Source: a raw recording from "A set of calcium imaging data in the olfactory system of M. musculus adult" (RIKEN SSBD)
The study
In vivo two-photon GCaMP imaging of sensory neurons, their axon terminals in glomeruli, and mitral/tufted cells, comparing activity during nasal airflow (natural breathing, artificial sniffing or continuous flow) and during odors at several dilutions.

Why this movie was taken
One recording of many, from a series with odor trials. Tracheotomized living mouse, olfactory bulb, GCaMP3 in mitral/tufted cells (dendrites in glomeruli, inferred). Odor: para-anisaldehyde 1:100 (from file name); artificial sniffing, one cycle per 0.6 s (inferred). Stimulus times are not recorded; onset near 55 s is inferred from other trials; offset unknown. Both panels show the same 509 x 509 µm field. Left: fluorescence. Right: dF/F against the 48-53 s mean; black no change, red to yellow to white increase, blue to cyan decrease. 88 frames, 0.429 s apart, 39.9-77.3 s of an 81 s recording, 3-frame running mean. No motion or bleaching correction; detector offset not subtracted. Sniffs are not resolved; fast flicker or banding may be aliasing.

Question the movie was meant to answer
Does fluorescence in this field change around the inferred odor time, and if so where, in which direction and for how long?

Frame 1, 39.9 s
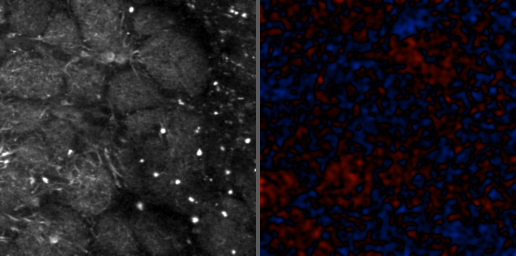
The glomerular layer of this mouse's olfactory bulb is in a pre-odor state, with mitral and tufted cell dendrites holding a resting calcium level that fluctuates only weakly. Each rounded patch of textured neuropil is a glomerulus, where the GCaMP3-labelled dendritic tufts probably supply most of the signal. The dark seams between them would hold unlabelled periglomerular cells, glia and vessels. A few bright bodies with radiating processes at one junction are probably superficial tufted cells; the scattered bright spots can't be identified from this frame.

From other work, sensory neurons expressing the same odorant receptor converge on one or a few glomeruli and release glutamate there. This depolarizes the tufts, and calcium enters through channels and receptors, while local interneurons inhibit them. Airflow alone can also drive some sensory neurons, so artificial sniffing may already impose a rhythm, unresolved here. Para-anisaldehyde will test which glomeruli are excited or suppressed above that background.

Relative to the later 48-53 s reference, most of the field shows only fine-grained noise. Calcium signal is slightly higher across the large upper glomerulus and several lower-left ones, and slightly lower in a small neighbour of the former. These coherent patches suggest spontaneous or airflow-driven activity, though slow drift or tissue movement could contribute.

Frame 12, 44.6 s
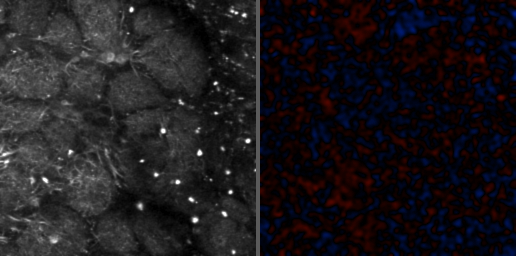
The mitral and tufted cell tufts remain at a fluctuating baseline, and no glomerulus shows a sustained rise or fall, as expected before the inferred odor onset. The strongly textured lower-left glomerulus, slightly above reference at 39.9 s, dipped below it within about a second, then wavered and is faintly raised again now. At 42.5 s its left-hand neighbour was raised while it was lowered, and the large upper glomerulus has fallen back toward reference.

Such quick, out-of-step reversals make slow drift, suggested earlier, a poor explanation for those patches; small tissue movements remain possible. Weak calcium changes shared by the tufts within one glomerulus are plausible, since those tufts receive common receptor input and are electrically coupled in other work. Sniff-driven input, sampled too slowly here, could alias into similar flicker. The small upper glomerulus is again slightly below its reference, probably because its activity or focus differed during 48-53 s.

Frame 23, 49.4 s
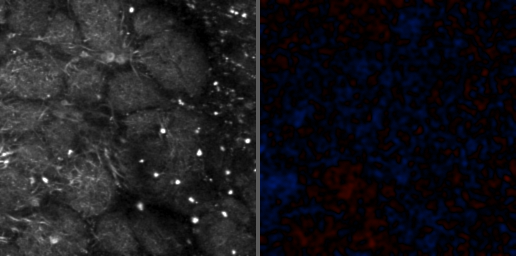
The mitral and tufted cells are still at their pre-odor baseline, with weak calcium fluctuations that each glomerulus follows separately. The textured lower-left glomerulus falls below reference at 45.5 s and again at 48.5 s, then is slightly raised by 49.4 s. Its left-hand neighbour also dips at 48.5 s but stays low as the textured one recovers.

Each dip roughly fills one glomerulus, without paired bright and dark edges, which favours a signal shared by its tufts over sideways tissue movement. Uneven spontaneous or airflow-driven receptor input, shaped by local inhibition, could produce this. A 0.6 s sniff sampled every 0.43 s would also alias into a false rhythm of about 1.5 s, so the apparent timing is unreliable.

The small upper glomerulus is again below reference, even inside the 48-53 s window, so its signal must rise later in that window. A modest later increase there need not be an odor response.

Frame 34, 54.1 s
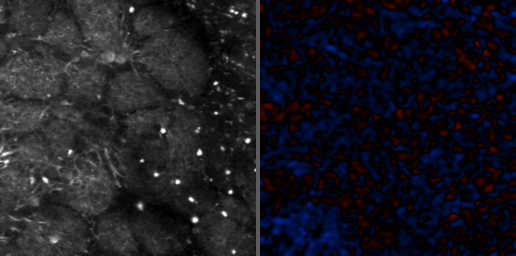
The mitral and tufted cells are still at their pre-odor baseline just before the inferred onset, and the glomeruli keep rising and falling separately. The tufts of the small upper glomerulus brighten at 51.1-51.9 s, the rise the last note expected, then fall below reference by 53.2 s. Part of its earlier low readings therefore reflects a reference that includes this brief rise.

The textured lower-left glomerulus and its left-hand neighbour are both raised at 52.4 s, but by 53.2 s only the neighbour stays up. The bottom-left glomerulus, raised at 50.2 and 51.9 s, is low from 52.4 s to now. Over the whole baseline the textured and bottom-left glomeruli fluctuate most regularly about every 1.5 s, the rhythm that 0.6 s sniffs would alias into, whereas the small upper one wanders more slowly. Airflow therefore probably drives some of these glomeruli and hardly others.

Since these swings, within about 6% of reference, precede the odor, a para-anisaldehyde response should be larger or last longer than they do. The bottom-left dip is no clear suppression yet, as its reference includes its own high phase.

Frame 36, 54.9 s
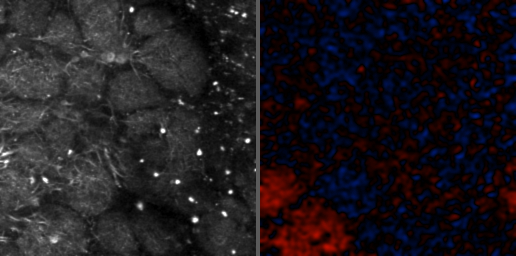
Mitral and tufted cell tufts in two lower-left glomeruli are now being driven above baseline, probably the first sign of the para-anisaldehyde response. The left-hand neighbour of the textured glomerulus reaches about 10% above reference, and the bottom-left glomerulus, about 4% below at 54.5 s, reverses to about 8% above across most of its neuropil. A smaller rise, about 6%, appears at the opposite edge of the field. The two lower-left rises exceed the earlier swings, and the timing fits the inferred onset, though persistence is still untested.

Odor-activated receptor axons probably release glutamate onto these tufts, depolarizing them and letting calcium enter. Their lead over other glomeruli is probably not biological: the rises share one band of scan lines, as expected if the drive arrived partway through a scan, and in two other trials of this odor neither glomerulus leads.

The textured glomerulus between them is slightly below reference. Such selectivity argues against a field-wide focus shift. Its dip could reflect reduced receptor input or inhibition, but is no larger than its pre-odor dips.

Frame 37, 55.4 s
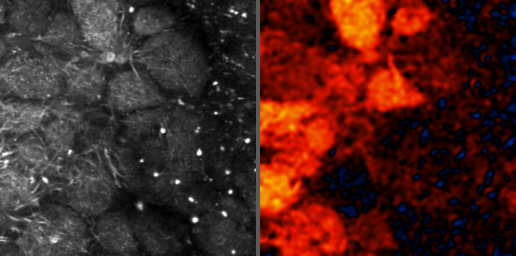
Para-anisaldehyde probably now recruits mitral and tufted cell tufts across many glomeruli. Within one frame calcium rises by 30-50% in the top glomerulus beside the tufted-like bodies, the small upper glomerulus, the central one and several along the left edge, while the two lower-left glomeruli climb further. These rises far exceed the pre-odor swings, though the running mean and line-by-line scan hide their true order. The opposite-edge patch rises a little more, to about 9%, so its tufts are probably weakly driven too.

A thin process entering the central glomerulus brightens with its neuropil, and a large body below the top glomerulus also rises. These are probably a tufted cell dendrite and soma, suggesting excitation beyond the tufts.

The textured glomerulus remains near reference, and the large upper one rises only weakly. Selective receptor input, shaped by local inhibition, fits this better than focus change. At this strong dilution many receptors may be engaged; scattered light could contribute to the faint rise between glomeruli.

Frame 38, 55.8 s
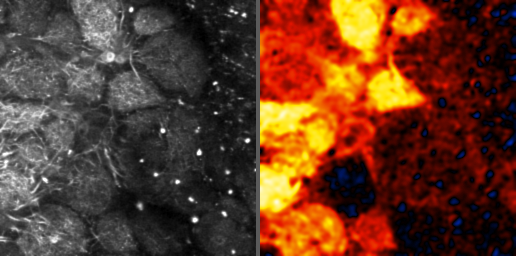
Mitral and tufted cell tufts are being driven harder by the probable para-anisaldehyde response, and calcium is still climbing in nearly every glomerulus that had begun to respond. The top, central and left-edge glomeruli rise most, several to 80-100% above reference. The glomerulus between the central and upper-left ones, weaker at 55.4 s, now climbs steeply, and a small neighbour of the bottom-left glomerulus joins. The bottom-left glomerulus reaches only about half as much as the strongest, probably because its receptors bind this odor less well or its tufts are more strongly inhibited. Continued receptor input and GCaMP3's slow kinetics could both contribute to the climb, and the running mean stretches it.

The central glomerulus's process and the large body below the top glomerulus brighten further, supporting dendritic and somatic excitation.

The textured glomerulus is the clear exception, staying at reference on average while its neighbours rise. Scattered light from them should lift it, so an underlying suppression may be masked, through inhibition or reduced receptor input; a fall that deepens and lasts will be the test. The large upper glomerulus remains only weakly raised.

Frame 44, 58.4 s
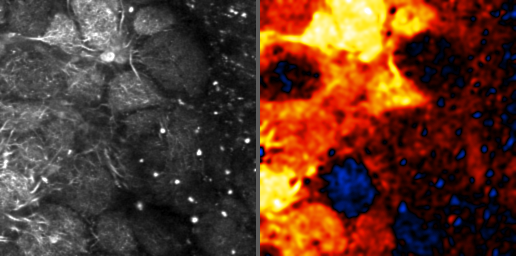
Mitral and tufted cell tufts now diverge in their probable para-anisaldehyde response, with some staying excited while others adapt or become suppressed. The left-edge glomeruli peak near 56.2 s; the upper ones then decline, while the lower one beside the textured glomerulus stays high. The central glomerulus weakens from about 56.7 s. A small glomerulus left of the top one responds late, climbing from about 55.8 s with a thin process, probably a dendrite, and reaching its maximum of about 120% only near 57.9 s. The top glomerulus stays strongly active.

The textured glomerulus falls clearly below reference from about 57.5 s and holds near -9%, deeper than its pre-odor dips of about 5%, so it is suppressed. The upper-left glomerulus drops from a clear rise of about 30% to reference by 58.4 s, and the large upper one loses its weak rise. Delayed inhibition, receptor adaptation or reduced transmitter release could produce these falls; in other work, mitral/tufted suppression usually came with reduced glutamate input (PMC8059884). A dim lower patch also sinks below reference. Continued strong responses nearby make a field-wide focus shift or simple odor offset unlikely.

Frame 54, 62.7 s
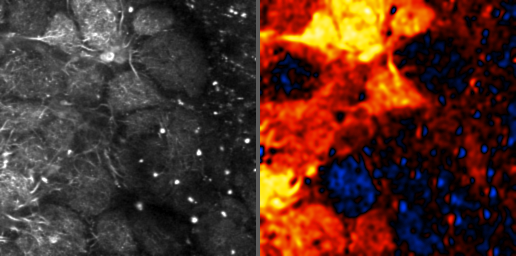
Mitral and tufted cells have passed from a rapid onset into a slow, uneven decline, with the probable para-anisaldehyde response still present about 8 s after the inferred onset. Since 58.4 s the top glomerulus, its late-responding neighbour, the central glomerulus and the one beside the textured glomerulus have each lost about a quarter of their rise. The bottom-left glomerulus loses slightly less, while the one between the central and upper-left glomeruli loses more than half. Receptor adaptation, reduced transmitter release and local inhibition could each differ between glomeruli; a gradual fall in odor concentration is also possible.

The textured glomerulus stays suppressed but stops deepening after about 59.2 s, suggesting that whatever reduces its drive has reached a steady level. Bleaching alone would have pushed it lower.

The large upper glomerulus has lost its weak rise and lies within about 1% of reference, with a few patches below it, as does dim neuropil beside the textured one. Any late suppression there is too weak to separate from fading scattered light or slight movement, indicated by paired edges at some bright spots.

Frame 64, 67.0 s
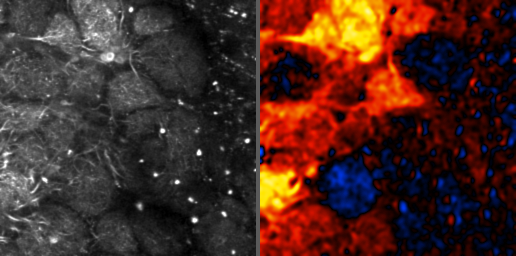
The mitral and tufted cells continue their uneven decline about 12 s after the inferred onset, with no shared, abrupt fall that would mark odor offset. Since 62.7 s, calcium has dropped by about half in the tufts of the bottom-left glomerulus, by a third or more in the small upper one and in the bottom-left one's small neighbour, and by over a quarter in the late responder. The central glomerulus dims along with its thin process, as expected if dendrite and tufts share the same drive. The top glomerulus and the large body below it lose little, and the lower-left one beside the textured glomerulus holds almost steady. Uniform bleaching cannot explain such differences; receptor adaptation, falling transmitter release or inhibition that varies by glomerulus probably can.

The textured glomerulus stays suppressed at a nearly constant level while its excited neighbours weaken, so its suppression does not simply scale with their tuft calcium. The large upper glomerulus dips only about 2% below reference but fills its own outline by 67.0 s. That favours weak late suppression over movement, although bleaching and fading scattered light could still contribute.

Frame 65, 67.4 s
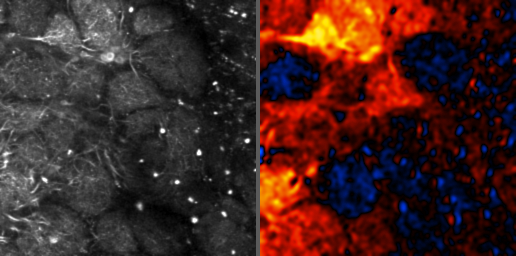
The mitral and tufted cells probably now begin to lose their para-anisaldehyde drive: within one frame the slow, uneven decline gives way to a faster fall shared by many excited glomeruli. Tuft calcium drops in the top, central and left-edge glomeruli and in the lower-left one beside the textured glomerulus, which had held almost steady. The textured glomerulus shifts the other way, its suppression becoming shallower and patchier. Opposite changes like these fit odor offset, with excess glutamate release and suppression both waning, better than bleaching or a field-wide focus shift. The running mean blurs the true start, and one frame cannot yet exclude a fluctuation.

The fall is not universal. The late-responding neighbour of the top glomerulus reverses its decline and begins to rise, from about 65 to 72%, and the bottom-left glomerulus holds its level. The upper-left glomerulus, near reference at 67.0 s, falls about 7% below it across most of its outline. This could reflect inhibition outlasting its excitation, or less scattered light masking an existing suppression. The large upper glomerulus stays weakly suppressed.

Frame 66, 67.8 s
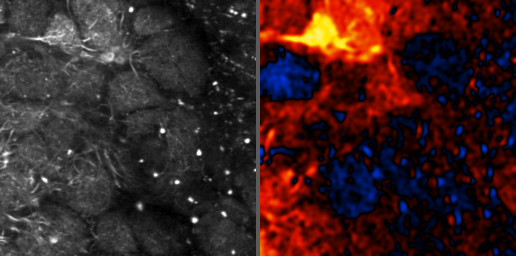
The mitral and tufted cells keep losing their probable para-anisaldehyde drive, and a second frame of shared fall makes a fluctuation unlikely and odor offset more likely; two other trials of this odor fall at the same time. Tuft calcium drops steeply in the lower-left glomerulus beside the textured one, and further in the top, central, small upper and left-edge ones. The bottom-left glomerulus, which held at 67.4 s, now joins them. GCaMP3's slow decay and the running mean probably make the loss of drive look more gradual than it was.

The late-responding neighbour of the top glomerulus does the opposite: its calcium climbs to about 84%, together with its process. A rise while its neighbours fall needs new drive, so release from inhibition, rebound or late receptor input is more likely than mere persistence.

The suppressed glomeruli also diverge. The large upper one stays within about 2% of reference, too weak to interpret. The upper-left one deepens to about 11% below and fills its outline, consistent with inhibition outlasting excitation, though scatter may contribute there. The textured glomerulus barely recovers further.

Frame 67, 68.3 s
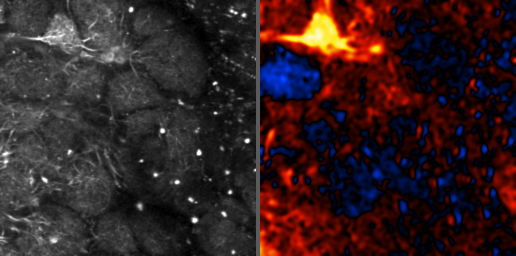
The mitral and tufted cells lose most of their remaining probable para-anisaldehyde excitation, yet one glomerulus gains drive. Tuft calcium collapses in the top glomerulus and nears reference in the central one, while the late-responding neighbour and its process climb to about 100%, up from 65% at 67.0 s. Since all these tufts carry GCaMP3, slow sensor decay cannot explain a rise. This is probably an off response, through release from inhibition, rebound or late receptor input; two other trials of the same odor repeat it. The patch at the opposite edge also brightens, to about 17%.

The large body below the top glomerulus falls with that glomerulus, as expected if it is one of its tufted cells. A smaller body just beside it stays bright, and active processes of the late responder reach toward it, so it may instead belong to the late responder, although slower somatic calcium clearance is possible.

The upper-left glomerulus deepens further, so its suppression still outlasts the shared offset. The textured and large upper glomeruli become patchier, consistent with waning suppression. A patch above the textured one dips below reference, but weakly enough to be fluctuation.

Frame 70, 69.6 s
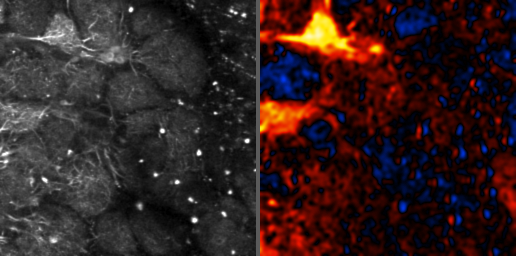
Mitral and tufted cell tufts in a left-edge glomerulus, just below the suppressed upper-left one, become newly active after the inferred odor offset. Their calcium is near reference at 68.3 s, climbs from 68.7 s and is strong by 69.6 s, with filaments at the glomerulus's inner edge brightening too. The rise respects its borders, so movement or scattered light is unlikely. It is probably an off response, through release from inhibition, rebound or late receptor input: in two other trials of this odor the same glomerulus rises at the same time, which spontaneous activity would not do. Neurons around glomeruli have shown offset responses in other work (PMC3578271). The opposite-edge patch also peaks, at about 20% near 68.7 s, and repeats in those trials.

The textured glomerulus returns to reference by 68.7 s and then sits slightly above it, so its suppression has ended. The upper-left glomerulus begins to recover, shallower and patchier. The patch above the textured one persists with a rounded outline, so weak suppression now seems likelier than the fluctuation I suggested.

The late responder has passed its peak near 68.3-68.7 s but stays strongly active. The small upper glomerulus falls below reference, but its high-phase reference makes this ambiguous.

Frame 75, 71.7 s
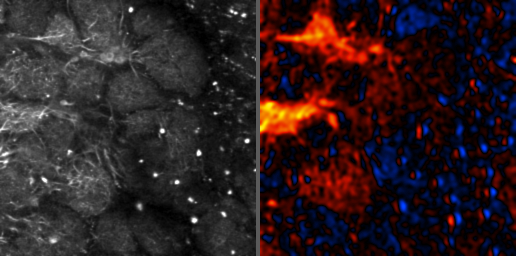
The mitral and tufted cells are mostly returning to baseline after the inferred offset, but two glomeruli on opposite courses still hold raised calcium. The late responder declines from its post-offset peak, steadily from about 69.6 s. Its processes and the smaller body below the top glomerulus dim with it, which supports the suggestion that they belong together. Its drive is probably waning, with GCaMP3 decay slowing the fall.

The newly active left-edge glomerulus instead climbs until about 70.9 s, then plateaus near 55-60%. Two filaments at its inner edge stay bright with it, probably dendrites sharing its excitation. A delayed, seconds-long rise fits an off response through disinhibition, rebound or recurrent excitation.

Suppression ends in the upper-left glomerulus by about 70.9 s and fades more slowly in the rounded patch above the textured one. By 71.7 s the textured glomerulus is raised about 12% across its outline, more than twice its largest pre-odor rise and repeated in another trial, so rebound after suppression is likely. The small upper glomerulus stays below reference and has sunk to about -9%, deeper than its pre-odor lows, which suggests weak suppression.

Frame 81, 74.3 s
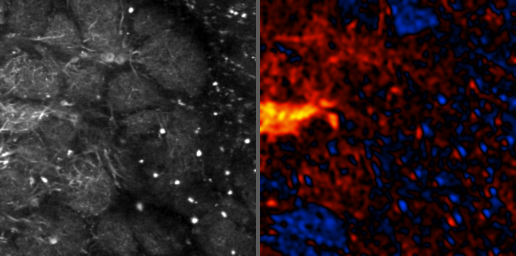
Mitral and tufted cell tufts in the left-edge glomerulus keep a nearly constant, strong calcium rise, together with its two inner filaments, while most of the late responder's excitation fades. A plateau now over 3 s long probably needs continued drive rather than slow GCaMP3 decay. This still fits an off response. The late responder's thin process stays faintly visible after its tufts have dimmed.

The upper-left glomerulus, released from suppression, holds about 10% above reference from about 72.1 s. The textured glomerulus stays raised by 8-14% until about 73.9 s, then weakens. Both exceed their pre-odor rises of 3-4%, and both rises repeat in two other trials of this odor, so rebound excitation after suppression is likely. Suppression in the rounded patch above the textured one has ended by about 73.4 s.

The bottom-left glomerulus falls below reference from about 73.0 s and fills its outline by 74.3 s, at about -7%. This could be delayed inhibition or reduced receptor input; resumed pre-odor fluctuation is still possible, since its reference included a high phase.

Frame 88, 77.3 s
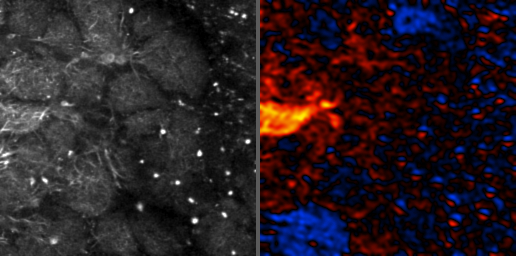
The mitral and tufted cells have mostly returned to weak, separate fluctuations, but the left-edge glomerulus is still strongly active when the movie ends. Its tufts and inner filaments hold their calcium rise for more than 8 s after it began, so continued receptor input, disinhibition or recurrent excitation is probable. Its end is never seen. Two other trials of this odor show the same long rise, which makes an off response much likelier than spontaneous activity.

The bottom-left glomerulus stays below reference for over 4 s and sinks to about -12%, and the small upper one to about -14%. Both are deeper than their pre-odor dips of 5-6% and recur more weakly in the other trials, so delayed suppression is likelier than resumed fluctuation, although their high-phase references exaggerate the depth.

The textured glomerulus is raised near 75 s, weakens at 76.0 s, rises again at 76.4 s, then dips patchily below reference by 77.3 s. Its rebound is probably ending, with a sniff-driven rhythm, aliased as before the odor, riding on it. The late responder slips slightly below reference and its process fades, so its excitation has ended. Paired edges at bright spots around 76 s indicate movement of about 2 µm, which cannot explain these glomerulus-filling signals.

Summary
In the mouse olfactory bulb, receptor axons of one type converge on a glomerulus and excite mitral and tufted cell dendrites, while interneurons inhibit them (known from other work). Here GCaMP3 reports calcium mainly in those dendritic tufts. From 39.9 to 54.1 s each glomerulus fluctuated weakly and separately, some probably with the sniffs, aliased to about 1.5 s. Two lower-left glomeruli rose by 54.9 s, a lead that scan timing probably explains, and many followed at 55.4 s, probably driven by para-anisaldehyde. The left-edge glomeruli peaked near 56.2 s; a small upper one joined from 55.8 s and peaked near 57.9 s. The textured glomerulus instead fell below baseline from about 57.5 s, and the upper-left one lost its early rise by 58.4 s. Excitation then declined unevenly, probably through adaptation, reduced release and inhibition. From 67.4 s most excited glomeruli fell together while the textured one recovered by 68.7 s, suggesting odor offset. The late responder instead rose again, from 65 to about 100% at 68.3 s, before fading. One left-edge glomerulus rose anew from 68.7 s and was still active at 77.3 s.

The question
Yes, fluorescence changes at the inferred odor time, and the movie shows where, in which direction and for how long. Stimulus times are unrecorded, but two other trials of this odor repeat the main changes at the same times, which strengthens the link to the odor. Increases begin at 54.9-55.4 s, fill many glomeruli by 55.4 s, remain strong at 62.7 s and largely collapse by 68.3 s, lasting about 13 s. The textured glomerulus is suppressed by about 10% from 57.5 to 68.3 s (62.7 s shows it well), then rebounds by about 10%. Later changes, seen at 77.3 s, include one strong rise and falls in the bottom-left and small upper glomeruli. Slow GCaMP3, three-frame averaging, line-by-line scanning and unresolved sniffs limit exact timing; scattered light and slight movement make weak changes uncertain.

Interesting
1. The left-edge glomerulus, strongly excited at odor onset, returned near baseline, then rose again for over 8 s, and the late responder brightened just before it. These are probably off responses through disinhibition, rebound or late receptor input. They recur in two other trials, so I am fairly confident of the link to offset, less of the cause. Varying odor duration would confirm that they follow offset; imaging receptor terminals would test for late input.

2. The upper-left glomerulus switched from brief excitation to suppression, deepest near 68.3 s, after most neighbours had dimmed, then rose above baseline. Inhibition may outlast excitation, though waning scattered light could have unmasked an earlier fall, and other work links mitral/tufted suppression mostly to reduced glutamate input (PMC8059884). I am fairly confident of the sequence, less of the cause. Imaging glutamate release, with GABA receptors blocked locally, would help.

3. Two neighbouring bodies below the top glomerulus part company at offset. The larger dims with the top glomerulus; the smaller stays bright with the late responder, then dims with it. They may be tufted cells of different glomeruli. The smaller one's assignment is tentative; dye-filling the cells or tracing them in a high-resolution stack would test it.

